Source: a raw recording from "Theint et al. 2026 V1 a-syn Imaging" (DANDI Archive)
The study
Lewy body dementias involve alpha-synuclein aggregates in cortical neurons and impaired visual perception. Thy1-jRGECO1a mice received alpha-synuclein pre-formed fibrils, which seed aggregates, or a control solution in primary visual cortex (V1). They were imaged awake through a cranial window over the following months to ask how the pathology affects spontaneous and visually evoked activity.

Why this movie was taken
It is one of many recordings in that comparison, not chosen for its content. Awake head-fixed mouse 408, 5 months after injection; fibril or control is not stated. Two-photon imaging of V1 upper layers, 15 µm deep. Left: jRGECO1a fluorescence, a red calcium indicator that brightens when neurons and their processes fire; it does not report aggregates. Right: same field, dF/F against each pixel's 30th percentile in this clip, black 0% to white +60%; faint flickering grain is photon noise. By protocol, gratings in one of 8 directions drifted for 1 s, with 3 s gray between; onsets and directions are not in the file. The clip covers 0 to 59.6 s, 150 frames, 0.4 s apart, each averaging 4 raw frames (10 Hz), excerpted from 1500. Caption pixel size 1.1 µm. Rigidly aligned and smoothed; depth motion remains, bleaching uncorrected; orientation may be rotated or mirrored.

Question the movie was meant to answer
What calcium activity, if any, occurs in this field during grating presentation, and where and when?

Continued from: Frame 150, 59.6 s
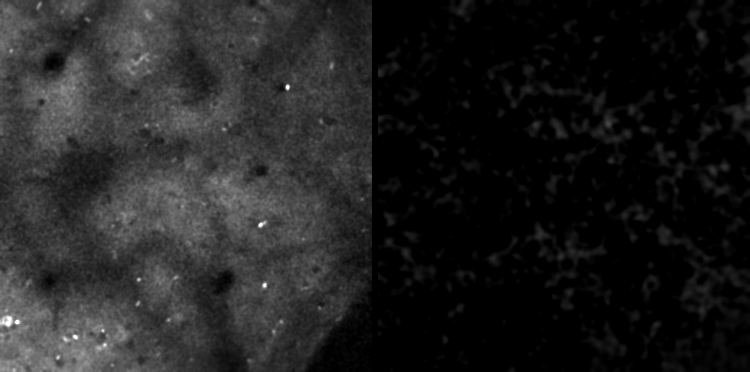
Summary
In layer 1 of V1, pyramidal apical tufts and the axons contacting them admit calcium when they fire, brightening jRGECO1a; extrusion and buffering then let it dim. Here a mostly quiet neuropil made brief shared rises, including around 0.0 to 0.4, 4.4, 8.4 to 11.2, 12.4, 18.4, 20.4, 22.8, 30.4, 35.6, 41.2, 48.4 and 56.4 s, usually falling back within a second or so. A few compact sites, probably varicosities, dendritic segments or small cells, fired more strongly. A central aligned pair peaked near 4.4, 8.0, 11.2, 12.4, 16.8, 20.0 and 25.6 s, with one member alone at 40.4 s and both at 56.4 s. A teardrop-shaped body fired at 18.4, 20.8, 23.2 and 32.4 to 32.8 s. Left-edge and lower-left sites were active at other times. Part of this activity follows a 4.0 s rhythm, the grating cycle. Strong local transients became rarer through the clip, while resting fluorescence fell only 3 to 4%, so bleaching explains little of the decline. Field-wide drops within 0.4 s are compatible with the indicator, whose signal halves in roughly 110 to 180 ms in Thy1 mice (PMC6181368). Persistent puncta did not follow the field-wide changes, so depth motion or illumination was at most a minor contributor.

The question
Yes: calcium activity occurs, and part of it keeps time with the gratings. Strong local transients cluster 0.4 to 0.8 s after each multiple of 4 s in the clip, with 46% of them in that fifth of the cycle. About 11% of small patches of the field vary at exactly 4.0 s, against about 3% or less at other periods well away from it. The same 4.0 s peak appears in four other grating recordings from this dataset, and not in a black-screen recording of this mouse a month later. The effect scales with local fluorescence, which argues against stray light from the screen. The central pair and left-edge site carry it clearly, the left edge about half a second later. Averaged over the field it is small, about 4% at its peak and roughly a tenth of the variance, and many strong events are off the beat (11.2, 18.4, 25.6, 30.4, 38.0 s). Onsets and directions are missing, so the exact latency, tuning and the split between visual drive and grating-evoked arousal or movement cannot be given. The movie also cannot address pathology, since the group is unknown.

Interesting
1. The teardrop-shaped body and its upward process brightened repeatedly, at 32.4 to 32.8 s with only mild neuropil activity. A rim about 12 µm across with a dim core stays in place between bursts, and jRGECO1a normally stays out of the nucleus (PMC4846379), so it is probably a small layer 1 neuron; a swollen dendrite is possible. I am fairly confident of real firing, moderately of identity. A z-stack with a structural label would test this.

2. The two members of the central pair fired together at 4.4, 12.4, 20.0 and 56.4 s but singly at 16.8, 25.6 and 40.4 s. They could be separate processes with overlapping tuning, each answering some of the 8 directions, or branches of one cell that sometimes fail. Confidence is low; stimulus logs would sort responses by direction.

3. Many compact puncta stayed bright from 0.0 to 59.6 s without following the neuropil signal. Lysosomal indicator is likely, since jRGECO1a accumulates in LAMP-1 lysosomes (PMC4846379), with lipofuscin as an alternative. Emission spectra, indicator-negative mice and LAMP1 histology would distinguish these.

